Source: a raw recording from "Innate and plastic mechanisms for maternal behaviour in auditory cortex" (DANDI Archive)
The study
Virgin female mice can learn to retrieve isolated pups while co-housed with a mother and litter. The authors imaged calcium in excitatory or inhibitory auditory cortex neurons of female mice during pure tones, pup calls and tempo-morphed calls, to ask how much sensitivity to pup calls is innate and how experience and oxytocin shape it.

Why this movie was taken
It is one of many recordings made to measure sound responses; nobody chose it for what it shows, and it may be uneventful. It shows inhibitory neurons in the left auditory cortex, in vivo, of a pup-experienced (co-housed) virgin female (C57BL/6). Pure tones in half-octave steps were played; sound times are not stored, so changes cannot be matched to particular tones. Single grey panel; a cell brightens as calcium rises with firing. The indicator is not named. About 3.9 frames per second; 230 frames, 0 to 58.62 s, cut from raw frames 977-1210 of 1450. A centred 5-frame running mean (1.3 s) blurs fast events; smoothing 1.1 px, fixed contrast, enlarged 1.5-fold. Motion and bleaching are uncorrected; flickering grain is photon noise. Scale not recorded; the view may be rotated or mirrored.

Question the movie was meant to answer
Do inhibitory neurons change in brightness while tones are played, and if so, which cells and when?

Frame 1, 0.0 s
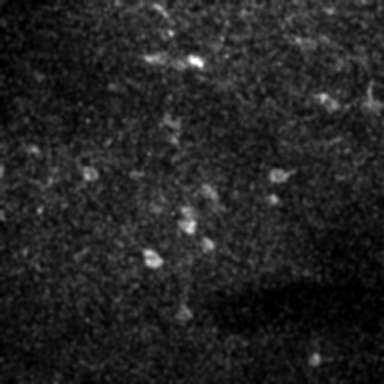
The sparse cell bodies here are inhibitory neurons of the auditory cortex, GABA-releasing interneurons that make up only a minority of cortical cells; the unlabelled excitatory majority probably fills much of the space between them. In other work, sound reaches such interneurons through thalamic and local excitatory inputs. Their spikes open voltage-gated calcium channels, and their GABA sets the gain, timing and tuning of neighbouring excitatory cells. The experiment probes which of them respond to tones in this co-housed female, whose inhibition may have been reshaped by experience with pups.

Several neurons carry the indicator in a ring of cytoplasm around a dimmer nucleus, clearest in the cell with a short process, probably a proximal dendrite, which suggests that they are intact and not overfilled with indicator. Thin neurite segments cross the plane elsewhere. The broad dark area lacking labelled cells is probably the shadow of a surface blood vessel.

Resting fluorescence differs widely: one compact soma or process is far brighter than the rest, while others barely rise above the neuropil. A single frame cannot separate firing from indicator expression or focal depth, so this is a starting level against which later calcium rises can be judged.

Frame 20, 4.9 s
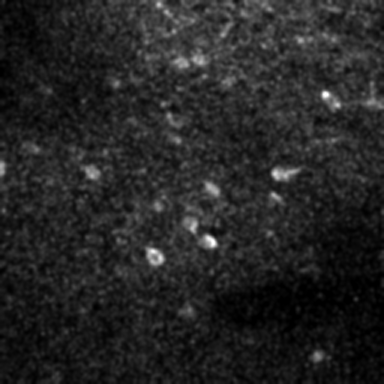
One inhibitory neuron, the upper of the touching pair near the centre, probably fired a burst. Its soma brightens between 0.8 and 1.5 s, peaks near 2 s at about twice its starting level, stays high to about 3.3 s, then fades by 4.1 s, while its partner changes little during the rise. A rise confined to one of two adjoining cells fits calcium entry during spiking, with a slower fall as calcium is cleared. Just before it peaks, the diffuse neuropil, probably interneuron dendrites and axons, brightens across much of the field until about 1 s and then falls by a fifth within about a second, so the burst may follow shared network activity. A tone could have driven it, but so could spontaneous input.

The compact structure that was brightest at the start dims within the first second, so its earlier level may have been a decaying calcium signal rather than expression alone.

The changes near 4.9 s are less certain. The small cell just below the pair brightens by more than half, but the ring-shaped cell's dendrite looks longer, other neurites appear and the pair's upper cell nearly vanishes. The tissue also slides sideways from about 3 s, so the focal plane has probably shifted, and the small cell's rise could be firing or a better-focused soma.

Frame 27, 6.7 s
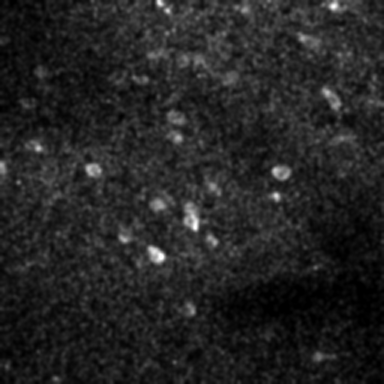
The tissue is probably moving back through the focal plane, so most changes here reflect which part of each neuron is being sampled rather than firing. The neuron with the dendrite loses that process between 5.4 and 6.1 s and becomes a closed ring around a dim nucleus, a slice through its soma. Calcium entry could brighten a soma but would not redraw its outline this way. Over the same second, faint somata come into view across the field while others fade, and the whole field slides sideways, as expected if the cortex shifts, perhaps with a postural movement.

The small cell just below the touching pair dims as the pair's upper cell reappears, so its brightness at 4.9 s was probably largely a focus effect; the upper cell's earlier fade may have been partly one too. The pair's lower cell brightens by 6.1 s, and the neighbouring ring-shaped soma fills in. Either could include a calcium rise, but neither can be separated from the depth change, so no tone response is established.

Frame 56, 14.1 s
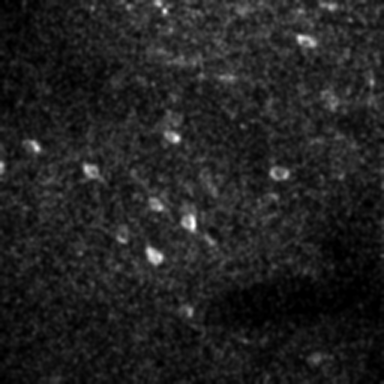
Inhibitory neurons across the field brighten together around 8 s and dim by 9.2 s: the touching pair's upper cell most strongly, with the neuron beside the pair on the opposite side from the small cell, the neuron next to the large bright soma, the ring-shaped soma and the spot below it. The diffuse neuropil rises and falls with them by about a tenth. Brief co-firing is therefore probable, because a shift in focus should dim about as many cells as it brightens, and here few dim. Cortical interneurons often share inputs, and gap junctions couple some of them (PMC5511827). Tissue movement still contributes: the field slides back sideways over the same seconds, the small cell just below the pair fades and recovers in antiphase, and the ring-shaped soma regains a dendritic stub.

From about 11.5 s the cortex probably settles at a slightly different depth. The ring-shaped soma loses its stub by 12.8 s and shows a darker nucleus, the spot below it fades to a faint trace, and the pair's upper cell dims while its partner stays bright. Farther away, one soma sharpens into a ring as an elongated cell nearby fades. In the upper stacked pair, the lower cell brightens gradually as its neighbour fades; this sustained, opposite change fits resampling better than a calcium transient. No tone response is yet secure.

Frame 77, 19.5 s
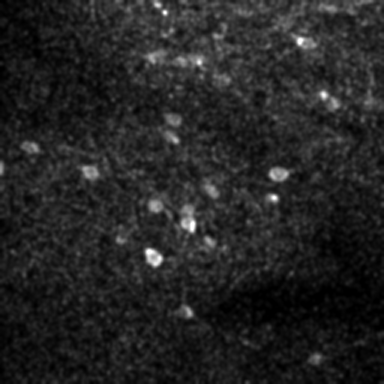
The touching pair's upper cell is the best candidate for firing: it rises in two steps, from about 15.5 to 17 s and again to a peak near 18.5 s, and fades by 19.5 s while its partner stays bright. This resembles its early burst, though a depth change could still contribute. The neuron beside the large bright soma peaks earlier, near 17.2 s, and is dim again by 19.5 s, so the two do not simply follow one movement of the tissue.

The cortex probably also drifts slowly back toward its earlier depth, since many neurons partly reverse their change of the preceding seconds. In the upper stacked pair, the lower cell dims as its neighbour re-emerges; the elongated cell reappears by about 16.6 s, and a patchy row of somata or neurites near the far edge strengthens gradually, as expected when a different layer of tissue enters focus.

The ring-shaped soma begins to brighten after 18.5 s, its dark nucleus partly filling in. The spot below it brightens most by 18.4 s and remains bright. Calcium may add to both, but refocusing could too. No rise can be assigned to a tone.

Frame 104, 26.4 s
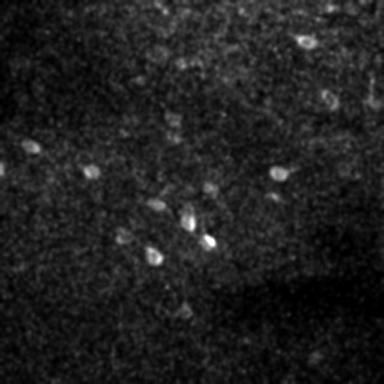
Several inhibitory neurons probably fire close together, and the ring-shaped soma is the most convincing. It brightens by half between 19.5 and 21.8 s while keeping its rim and dim nucleus, stays high to about 25 s and has faded by 26.4 s. A thin dendrite lights up beside it at 20.5–21 s, as expected if spikes spread into it, while the spot just below dims, so a general refocusing of this region is less likely. The elongated neuron and the far soma also peak near 21.5 s, and neuropil toward the far edge swells at about 20 and 24 s, which fits shared input.

The touching pair's lower neuron brightens by a third to 20.5 s, weakens around 23.0 s, brightens again at 24.1–25.1 s and fades by 26.4 s; its upper partner peaks between these rises, near 22 s. A long, thin neurite leading toward the lower cell shows best near each of its rises and fades first. It could be that cell's dendrite, since thin processes clear calcium faster than somata, though focus may contribute and its owner is unresolved.

At 22.5–23.0 s, three separated neurons brighten: the small cell below the pair, one beyond the upper stacked pair and one beside the large bright soma. Shared input is possible, though other cells dim then. The small cell peaks at 26.4 s, probably firing, as the far row fades. Tone responses remain unproven.

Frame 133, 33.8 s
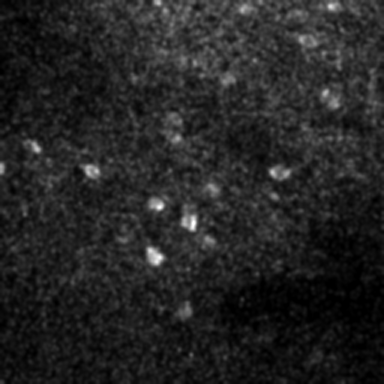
The small cell below the touching pair probably stopped firing after its peak: it is still bright at 27.6 s, much dimmer by 28.9 s and faint from 31.2 s. That decline fits calcium being pumped out and sequestered, although a depth change could also have reduced its signal. As it fades, an isolated soma on the side opposite the ring-shaped cell rises by about half to a peak at 27.9 s and is back near its starting level by 29.5 s. It holds a compact outline throughout, so a brief calcium transient is probable.

The long neurite reappears at about 27 s, passing the neuron beside the pair, and is gone by 28.9 s. The pair's lower soma brightens modestly with it, peaking at 27.4 s, and stays bright afterwards, so spikes from that soma could have lit the neurite. The cortex is also shifting: between 26 and 28 s the field slides sideways, the ring-shaped soma loses its stub, and a more distant soma opens into a ring around its nucleus, so focus may contribute to both the neurite and these changes.

The neuron beside the pair, dim at 28.9 s, brightens gradually to a compact, bright soma by 33.8 s. It may be firing, but its changing outline suggests that refocusing contributes. No tone response is established.

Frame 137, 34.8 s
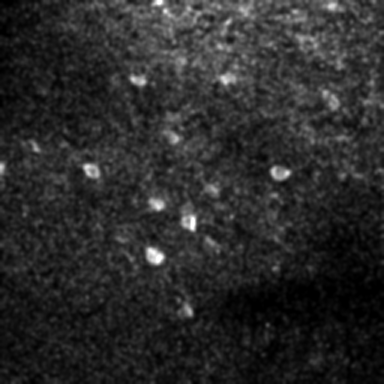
Interneuron activity probably surges toward the far edge, where the diffuse neuropil brightens by about a third within a second while neuropil on the opposite side of the field changes little. With the indicator restricted to inhibitory neurons, this glow is probably calcium in their dendrites and axons; in striatal interneurons such neuropil signals report collective spiking (PMC6338468). So regional a rise is hard to explain by illumination, and the somata elsewhere keep their outlines, which makes a large depth shift less likely.

The strongest candidates for firing are two separated somata beyond the upper stacked pair. One emerges from near background at 34.0 s and the other, already faintly visible, brightens alongside it; both remain bright at 34.8 s. The ring-shaped soma, the large bright soma below the touching pair and the stacked pair's lower cell rise with them by roughly a fifth to a third, so shared synaptic input is the simpler explanation. A change of focus may still contribute, because one far soma becomes harder to tell from the bright neuropil and another cell fades. The running mean slows the apparent onset, so the true surge may have been faster. Without sound times, no tone response is established.

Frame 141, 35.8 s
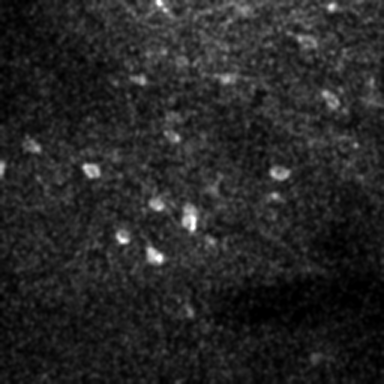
The surge toward the far edge subsides: the neuropil there loses much of its added brightness by 35.8 s, and the two separated somata that rose with it dim from 35.1 s. Their shared rise and fall over about two seconds fits joint firing followed by calcium clearance. Focus probably also changes, because one of them gains thin processes on either side as its body weakens, the faint neuron between the touching pair and the ring-shaped soma gives way to a branching process, and a far soma resolves into a rim around its nucleus.

The most striking rise is in a neuron beside the large bright soma below the touching pair. It nearly doubles from a faint trace at 34.8 s to a bright, partial ring by 35.6 s, after most of the field has begun to dim. Firing is probable, although the neighbouring bright soma narrows and gains a pointed stub meanwhile, so a new slice may add to it. The touching pair's upper cell climbs over the same second and the spot below the ring-shaped soma strengthens. Two neighbours rising as the wider surge ends could reflect a different input or a release from inhibition. No tone response is established.

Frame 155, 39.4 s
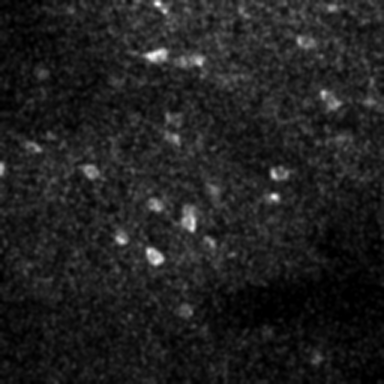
The neuron beside the large bright soma probably fires in two bouts: it peaks at 36.1 s, weakens by about 37 s, peaks again near 38.1 s and is fading by 39.4 s. It keeps the same compact shape through both peaks, and the touching pair's upper cell rises and dips at nearly the same times, so the two may share an input.

Three neighbouring inhibitory neurons toward the far edge show the largest rise. Only faint patches mark them at 37.6 s; they appear at 38.1 s, and the largest is bright, with a tapering process, by 38.9 s and still bright at 39.4 s. Neighbours could fire together, but the largest cell gains a clear outline as well as brightness, which suggests that a new slice contributes. Near the vessel shadow, a streak becomes a rounded soma, again as a depth shift would produce.

The long neurite returns at 36.3–37.1 s and is largely gone by 38.1 s, while the touching pair's lower soma persists, so calcium clearing from a thin process and loss of focus both remain possible.

The spot below the ring-shaped soma peaks at 38.9 s and slips slightly by 39.4 s. Its neighbour's rim changes only modestly, so a calcium rise is plausible, but its timing overlaps the depth shift. No tone response is established.

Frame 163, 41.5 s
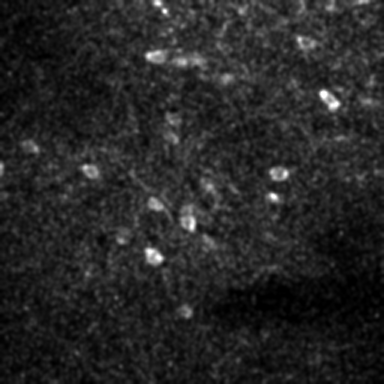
Inhibitory neurons and the neuropil between them brighten together across the field toward 41.5 s, so shared activity is probable. The diffuse neuropil climbs by about a sixth from 40.2 s, and the ring-shaped soma, the neuron beside the touching pair and one of the separated somata beyond the stacked pair rise with it. Fine neurites appear across much of the field, and the long neurite returns by 41.2 s; calcium entering dendrites and axons would reveal them just as a new slice would.

The elongated inhibitory neuron beyond the ring-shaped soma shows the strongest rise. One end of it brightens by 40.2 s, and the rest follows until the whole cell is bright at 41.2–41.5 s. Sustained calcium entry fits this climb and its timing, but the cell also changes from a patchy shape to a crisp rod with a dim centre, probably its nucleus, so a better-centred slice may add to it.

Other cells go the opposite way. Of the three far-edge neighbours, the largest loses its tapering process and shows a dimmer interior by the end, and the neuron beside the large bright soma fades to a faint rim, through either calcium clearance or refocusing. No tone response is established.

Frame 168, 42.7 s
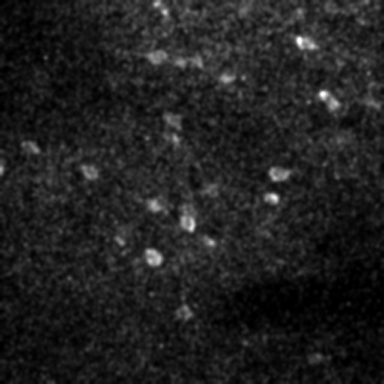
The field-wide rise ends within about a second: the diffuse neuropil falls by about a seventh between 41.7 and 42.7 s, and the elongated neuron, the neuron beside the touching pair and the ring-shaped soma dim with it, as calcium clearance after shared activity would produce. The long neurite persists to 42.2 s but is nearly gone by 42.7 s, and the branching process between the touching pair and the ring-shaped soma shrinks to a faint patch.

The cortex probably also moves. The field steps slightly sideways just after 42 s, the ring-shaped soma regains a short stub, and a faint soma emerges beyond the vessel shadow from about 42.0 s. Calcium clearance alone would not make structures appear, so the loss of the neurites cannot be assigned wholly to either cause. The elongated neuron dims unevenly, one end staying bright, which also suggests some refocusing.

The best firing candidate is the far soma beyond the elongated neuron, which brightens from 42.0 s, against the general decline, and stays bright. Its dim centre fills in as it does so, however, so a new slice remains plausible. The small cell below the touching pair becomes slightly more compact and brighter. No tone response is established.

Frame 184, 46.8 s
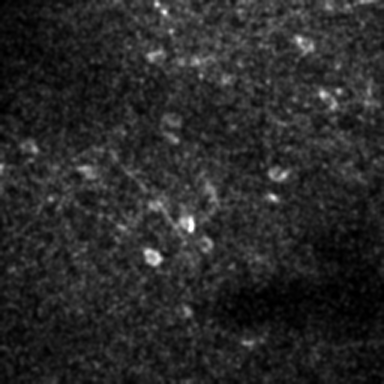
The cortex probably drifts slowly in depth until about 46.1 s and then shifts faster, bringing a layer rich in interneuron dendrites and axons into the imaging plane. The long neurite and a mesh of finer processes appear at 46.8 s, while a curved process between the touching pair and the ring-shaped soma takes shape from 45.6 s. The small cell below the pair changes from a compact spot to a ring around its nucleus, and the ring-shaped soma loses its stub, so these cells are being cut at new levels. Neuropil brightens over the same second across the whole field, by about a fifth; calcium entering dendrites and axons could add to this, and the animal's movement and cortical activity may have changed together.

The spot below the ring-shaped soma holds its brightness to about 45 s and then declines, a slow course that calcium clearance could produce. The far soma beyond the elongated neuron dims by 43.5 s, but later reopens as a rim; this weakens its earlier case for firing. Two of the far-edge neighbours are better candidates: the largest and the outermost stay bright to 46.1 s, the largest strengthening from 44.8 s. Both fade with the faster shift, so neither firing nor a tone response is established.

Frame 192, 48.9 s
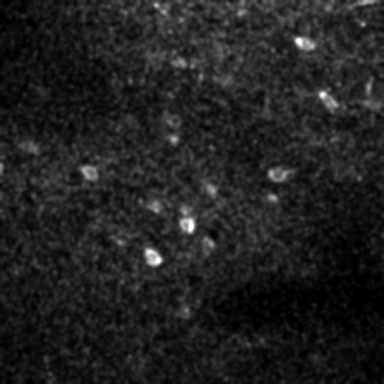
The cortex probably returns to a depth it occupied near 42.7 s, taking the layer of interneuron dendrites and axons out of the imaging plane. The long neurite and the finer mesh fade between 47.1 and 48.1 s, the curved process shrinks to a compact spot, and the ring-shaped soma regains its stub. The small cell below the touching pair loses its ring, while a soma on the far side of the long neurite opens into one. The neuropil dims across the field over the same seconds, which calcium clearance after a shared burst could also explain.

The touching pair's lower neuron is a modest firing candidate. It is brightest at 47.5–48 s, just after the neurites and neuropil peak, and fades by 48.9 s, but its centre also changes as the slice moves.

The far soma beyond the elongated neuron brightens from 47.6 s, its centre filling in, and peaks around 48 s. It did the same at 42 s, also as the neurite faded and the stub returned, so this rise probably tracks depth more than firing. The elongated neuron brightens only slightly by 48.6 s and sharpens into a rod, so a new slice is enough to explain it. No tone response is established.

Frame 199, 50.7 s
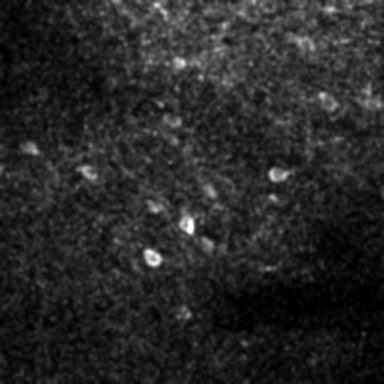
Interneuron activity probably begins to surge toward the far edge at the end of this interval. Neuropil there brightens diffusely from 50.2 s, and one spot in the far row grows by more than half by 50.7 s. Shared calcium entry into axons and dendrites could raise such a region broadly, as it probably did near 34.8 s, while a layer richer in neurites entering focus could add to it.

The cortex probably holds nearly the same depth until about 49.4 s and then shifts again. The far soma beyond the elongated neuron breaks into faint patches by 50.7 s, and the elongated neuron stays a crisp rod to 49.7 s, then widens into a dim rim. Calcium clearance may contribute to both declines, but the changed outlines weaken the elongated neuron's earlier case for firing. The large bright soma below the touching pair opens around its nucleus, and a thin process appears beside the vessel shadow.

The touching pair's lower neuron dims to about 50.2 s and has started to rise again by 50.7 s. The ring-shaped soma is a modest firing candidate, its rim strengthening from 50.2 s, although its stub changes too. No tone response is established.

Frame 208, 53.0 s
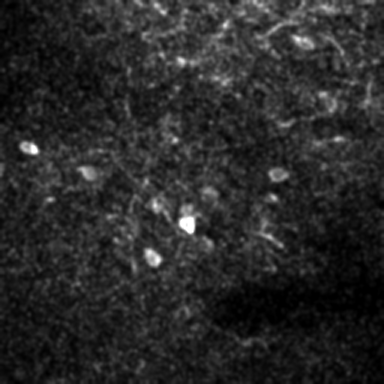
The far-edge surge peaks near 51.4 s, when neuropil there stands about three-quarters above its level two seconds earlier, and the far-row spot peaks with it; the opposite side of the field brightens much less. Regional activity in interneuron dendrites and axons is therefore probable. The glow falls by 52.5 s.

The touching pair's lower neuron is the best firing candidate: it brightens by more than a quarter and its centre fills in by 51.2–51.7 s, during the surge, and it stays bright. Sustained calcium entry fits, though a slice missing the nucleus could contribute. An isolated soma on the side opposite the ring-shaped cell climbs by about three-quarters to 52.2 s and remains bright; its outline sharpens too, but its start during the surge suggests shared input.

The cortex probably also drifts in depth, mainly as the surge fades. The branching process between the touching pair and the ring-shaped soma is faint by 51.2 s and distinct by 52.7 s, long neurites near the far edge stay crisp while the diffuse glow dims, and the pair's upper cell re-emerges by 52.7 s. The ring-shaped soma keeps its stub to about 52.2 s, then becomes a dimmer closed oval; calcium clearance could dim it but would not redraw the processes around it. No tone response is established.

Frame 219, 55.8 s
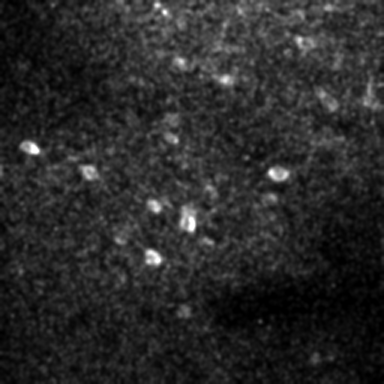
The isolated soma on the side opposite the ring-shaped cell is the strongest firing candidate: it climbs further to a peak at 54.8 s, at more than twice its level before the climb began, and is fading by 55.8 s. It stays compact and well outlined throughout, so sustained calcium entry is probable.

Other inhibitory neurons join from about 54.5 s as the neuropil brightens again. The ring-shaped soma's rim strengthens by about two-fifths, mostly after 54.8 s and with its centre still dim, while the soma across the touching pair loses its process and brightens, and one of the separated somata beyond the stacked pair rises. So many simultaneous rises with few falls favour shared input, although the ring-shaped soma's stub comes and goes, so refocusing may contribute.

The cortex probably also drifts out of the layer rich in interneuron dendrites and axons. The branching process between the touching pair and the ring-shaped soma weakens from about 53.5 s and is gone by 55.8 s, with the far-edge neurites fading too, and a faint soma rounds up beside the vessel shadow. The touching pair's lower neuron stays bright and filled to 54.3 s, then dims and opens a dim centre by 55.3 s while one side remains bright; calcium clearance and a slice re-entering the nucleus could both explain this. No tone response is established.

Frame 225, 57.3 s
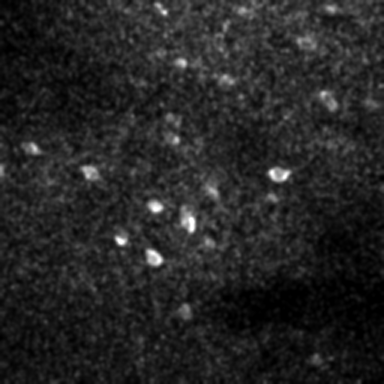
The best firing candidate is the neuron beside the large bright soma below the touching pair. It climbs from a faint patch at 55.8 s, slowly at first, to a bright, compact cap by 56.8 s and remains bright at 57.3 s. Sustained calcium entry could do this, and the running mean would soften a sharper onset. However, the large bright soma fills in around its nucleus over the same second, and the neuron beside the pair becomes brighter and more compact. Shared input could raise all three, but a new slice through neighbouring cells would too.

The cortex is probably still shifting depth. A far neurite beyond the elongated neuron is lost by about 56.6 s, that neuron opens a dim centre, and the process between the pair and the ring-shaped soma strengthens. The isolated soma opposite fades mainly after 56.6 s, through calcium clearance or loss of focus. The ring-shaped soma keeps its bright rim as its stub reappears, so its earlier rise remains ambiguous. No tone response is established.

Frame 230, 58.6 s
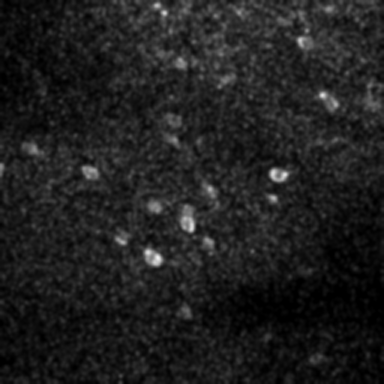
Activity probably subsides across the field as the recording ends. The neuropil falls to about its lowest level of the movie, and most of the inhibitory neurons that were bright near 57 s dim with it, as calcium clearance after shared firing would produce. The neuron beside the touching pair fades steadily from about 57.6 s, and the one beside the large bright soma shrinks to a faint rim, mostly after 57.9 s. The large bright soma, which had filled in with them, dims slightly and shows a darker centre again, so a change of slice may have contributed to their rise and fall.

The cortex is probably also shifting depth. The touching pair's lower neuron dims and opens into a ring by 58.4–58.6 s, the ring-shaped soma loses its stub and closes around a darker nucleus, and the process between them curves and lengthens. The far soma beyond the elongated neuron also resolves into a rim.

Inhibitory neurons changed brightness throughout, several probably fired and some did so together, but this movie establishes no tone response.

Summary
Inhibitory auditory cortex neurons receive thalamic and local excitatory input and release GABA, which in other work sets the gain, timing and tuning of neighbouring excitatory cells. Their spikes admit calcium, which the indicator reports in cytoplasm around a dimmer nucleus and in dendrites and axons.

The movie shows sparse interneurons brightening one by one and together. The touching pair's upper cell probably fired at 0.8–3.3 s and again near 18.5 s. The ring-shaped soma doubled between 18 and 21.8 s and faded by 26.4 s, as the pair's lower cell rose twice (20.5 and 24.1–25.1 s). The small cell below peaked at 26.4 s and faded by 31.2 s. The neuron beside the large bright soma peaked at 36.1 and 38.1 s, and an isolated soma at 27.9 and 54.8 s.

Neuropil also brightened in recurring pulses, near 1, 8, 34.8, 41.5, 47, 51.4 and 56 s, the 34.8 and 51.4 s pulses mainly toward the far edge. During several of them many somata rose and few fell. The tissue also moved: outlines were redrawn near 4–7 and 46–48 s, and smaller shifts are probable at other times. The same population persisted, with no lasting overall rise.

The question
Partly. Inhibitory neurons did change in brightness, singly and in groups, but the movie does not show that tones caused it. The strongest firing candidates are the touching pair's upper cell (0.8–3.3 s), the ring-shaped soma (19–26 s), the small cell below the pair (peak 26.4 s), the neuron beside the large bright soma (36.1 and 38.1 s) and the isolated soma (51–56 s). Rises shared by many cells and the neuropil near 8, 34.8, 41.5 and 56 s probably reflect common activity. Changes near 4.9 and 46.8 s are less secure, because outlines and processes change with brightness. Without sound times, spontaneous firing and tone responses cannot be separated, and unchanged cells cannot be called unresponsive.

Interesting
1. The neuropil pulses are partly regional: far-edge areas rise and fall together, and the opposite side follows them only loosely. Pulses of similar size also occur in a pup-call recording of this same field, so they are not specific to tones. They may be collective interneuron spiking, as shown for neuropil of striatal interneurons (PMC6338468), driven by sound or by arousal. Confidence is moderate for activity, low for its cause. Timed tones with silent trials, pupil and locomotion records would test it.

2. A long neurite leading toward the touching pair's lower soma tends to brighten with that soma, here and in the pup-call recording of the field. It may be that cell's dendrite, or a process sharing its input. Confidence is low to moderate, because depth shifts can also reveal it. A structural stack to trace it, with a calcium-insensitive reference, would decide.

3. The touching pair often changes independently. Adjoining interneurons may receive different inputs or belong to different subtypes. Confidence is low to moderate, because their somata may sit at different depths, and axial shifts of a few micrometres are known to mimic activity in small structures (PMC7318612). Rapid volumetric imaging followed by subtype staining or paired recording would test this.

